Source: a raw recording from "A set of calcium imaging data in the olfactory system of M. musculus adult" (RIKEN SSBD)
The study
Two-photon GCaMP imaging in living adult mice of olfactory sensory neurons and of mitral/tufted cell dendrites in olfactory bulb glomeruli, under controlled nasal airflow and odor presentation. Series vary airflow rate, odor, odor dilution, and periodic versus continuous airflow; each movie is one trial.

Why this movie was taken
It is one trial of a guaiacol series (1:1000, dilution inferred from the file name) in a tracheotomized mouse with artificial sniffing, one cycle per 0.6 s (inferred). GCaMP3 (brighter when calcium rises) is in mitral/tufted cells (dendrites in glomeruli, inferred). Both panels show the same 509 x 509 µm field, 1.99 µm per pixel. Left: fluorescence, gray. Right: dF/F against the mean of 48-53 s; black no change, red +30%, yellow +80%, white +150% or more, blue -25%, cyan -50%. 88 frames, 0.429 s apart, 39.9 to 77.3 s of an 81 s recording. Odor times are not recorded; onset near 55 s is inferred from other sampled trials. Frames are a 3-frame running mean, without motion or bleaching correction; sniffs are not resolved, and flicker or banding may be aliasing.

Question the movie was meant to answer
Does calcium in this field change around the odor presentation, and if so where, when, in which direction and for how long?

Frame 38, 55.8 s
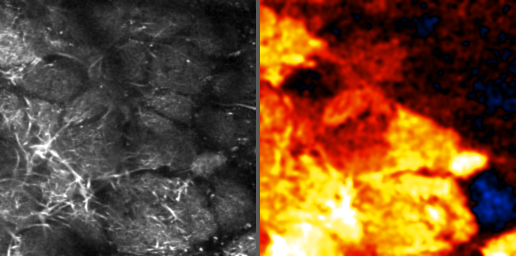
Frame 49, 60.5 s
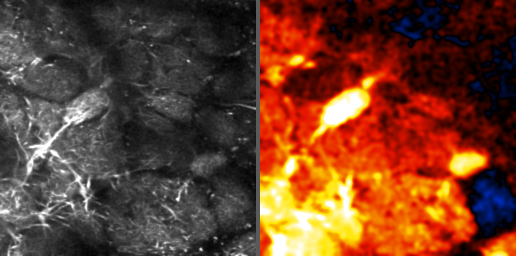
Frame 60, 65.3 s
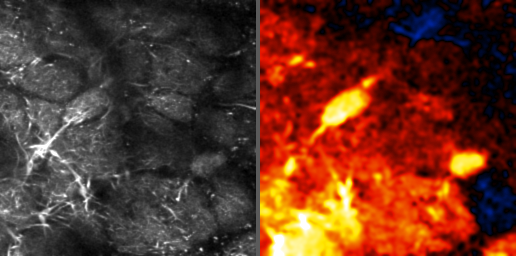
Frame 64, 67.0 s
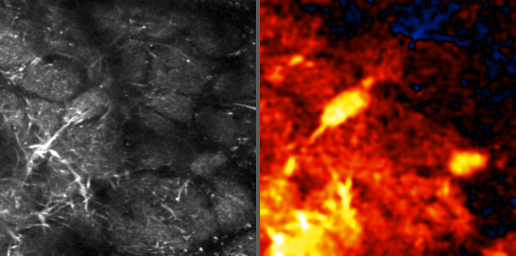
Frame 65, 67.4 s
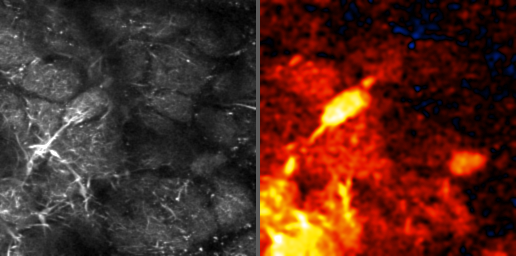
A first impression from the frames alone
One glomerulus starts late, becomes among the strongest, and outlasts the odor with its shaft and small body. Frames: it is only about +40% at 55.8 s when neighbours approach +80% to +150%, exceeds the scale in its core by 57.5 s, stays near +90% through the drop at 67.0-67.8 s, then decays over several seconds to +7% at 73.9 s. The shaft and small body follow it. Scan timing cannot explain either lag, because tufts on both sides change earlier. Knowledge: mitral cells can show long-lasting depolarizations with prolonged dendritic glutamate. Inference: a regenerative dendro-dendritic loop fits both the slow start and the long tail, whereas slow odor binding and unbinding at its receptor would also give both.

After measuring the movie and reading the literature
One glomerulus builds slowly and outlasts the odor
When a smell arrived, one patch of mouse olfactory bulb and the dendrite leading from it brightened over about 1.5 seconds and stayed bright for seconds after most neighbours switched off, but it began with its neighbours, a second patch did much the same, and slow responses of this kind are already known.

What could not be tested comes first: there is one trial, no presynaptic signal and no concentration series, so the cause of this behaviour cannot be decided here.

What is seen is clear. Several glomeruli in this field jump almost at once when the odor arrives, and most drop within about a second when it ends. The elongated glomerulus left of centre does neither. Its mitral/tufted calcium climbs through +11, +39, +86, +134 and +164% in successive frames from 55.4 s, peaks near +188% at 58.6 s, is still +92% at 68.3 s when the fast glomeruli are at or below baseline, and reaches +8% at 73.9 s. Lateral drift, repeated frames and saturation do not explain it.

'Starts late' is not supported. The movie is a 3-frame running mean, confirmed in the noise. Undoing it puts the first rise in raw frame 38, the same frame as the top-left glomerulus and the adjacent tuft, but at 17% of its eventual level while they are at plateau. It needs three more frames, about 1.3 s or two nominal sniffs, and subtracting surrounding neuropil keeps this.

Nor is it the only one. Of eight responding ROIs, two build this slowly, three keep over half their level after offset, and two do both. The bottom-left glomerulus lasts longest, +33% at the movie's end. The adjacent tuft has a tail without a slow build, though it may receive bleed from its neighbours. The shaft follows the elongated glomerulus to the node, beyond which the branch follows the bottom-left one; that it is a dendrite is inferred.

A filter fitted only to the elongated glomerulus's rise predicts its tail from four fast neighbours (R2 0.66-0.95), which suggests graded integration. The same test fails for the bottom-left glomerulus and the tuft, and it misses the plateau at odor offset. So no single linear account covers all three. Slow input from this receptor's sensory neurons remains my first choice at about 50%. A recurrent loop, release from inhibition as neighbours switch off, and slow calcium clearance each stand near 15%. The indicator itself is not limiting, since another glomerulus that peaks at +156% shuts off promptly.

The nearest opened paper, PMC8059884, reports slow facilitating glutamate rises and prolonged returns in single mouse glomeruli, mirrored by postsynaptic calcium. Slice work reports limited recurrent excitation (PMC8664379). What is left is a well-measured case of both features together in two glomeruli, in one trial. The source paper could not be read.

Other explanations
(a) Regenerative dendro-dendritic glutamate loop / long-lasting depolarization, about 15%. For: slow build plus tail in 2 of 8 ROIs; the linear filter fails for bottom-left. Against: graded rise without an abrupt step; slice work found limited recurrent excitation (PMC8664379); the tuft shows a tail without slow build. Not excluded: a graded loop looks like a filter.
(b) Inhibition early, released at offset, about 15%. For: as fast glomeruli switch off, bottom-left goes 56 to 68%, round 24 to 34%, the negative patch 0 to +14%, and the elongated one +6 points where its trend was -16 (SD 3.6). Against: the tail lasts seconds; PMC8059884 found little evidence for lateral suppression.
(c) Slow calcium clearance or GCaMP3 kinetics in these dendrites, about 15%. For: linear-filter behaviour of the elongated glomerulus. Against: the small right glomerulus (+156% peak, 76% just before offset) is off within about 1 s, so the indicator alone is not limiting.
(d) Artefact as the main cause, about 5%: lateral drift, scan order, running mean, clipping and bleed tested. Axial shift was tested only indirectly, and sharpness did dip 13% during the odor.

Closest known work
NEAREST: PMC8059884 (opened, passages), glutamate imaging on mouse mitral/tufted dendrites. SAME: glomeruli in one field answer one odor differently, with slow 'facilitating' rises or prolonged slow returns after offset; glutamate and postsynaptic calcium match (facilitation index r=0.87 anesthetized, 0.90 awake). DIFFERS: 2-4 s odor, no guaiacol in the passages read, no artificial sniffing after tracheotomy seen there; slow rise and slow return are listed as separate patterns. LEFT AS NEW: only that both occur together in 2 of 8 ROIs of one trial, with the shaft following.
PMC8664379 (opened, passages): slices; limited recurrent excitation between tufted cells; mentions glomerulus-wide long-lasting depolarization. Bears on the loop, not on odors in vivo.
PMC13066794 (opened, passages): long-lasting mouse glomerular activity after odor, anticorrelated with the odor response; here some strong responders persist instead.
PMC8092659 (opened, passages): NCKX4 knockout slows receptor-neuron termination; no bulb imaging in the passages read.
PMC3610170 (opened, passages): GCaMP2 mitral/tufted maps; this pairing not found in the passages read.
PMC3761593 (odor afterimage): attempted, not in the open collection. Matsumoto et al. 2009 on persistent mitral discharge: citation only.

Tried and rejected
Scan order as cause of the slow rise: rejected; the top-left glomerulus (above) reaches plateau in the raw frame in which the elongated one is at 17%, as do the adjacent tuft and, nearly from zero, the triangular glomerulus below. Running mean: rejected by deconvolution. Neuropil bleed as cause of the slow rise: rejected. Lateral drift: at most 0.2 px in any frame. Focus: not the cause of the tail (sharpness near baseline then), but not fully excluded during the odor (13% dip, part of which may be added diffuse light). Response size as cause of the tail: peak against tail rho -0.15 over 258 non-independent grid patches; later half-rise against tail rho 0.54, descriptive only, with some patches at the panel edge. One common linear filter for all persisting ROIs: rejected, predicts the tail in 1 of 3. A single dendrite with one time course from elongated to bottom-left glomerulus: rejected, changes over at the node. Earlier whole-trace filter fits were also poorer for bottom-left (R2 0.69-0.85). First script failed on an import.

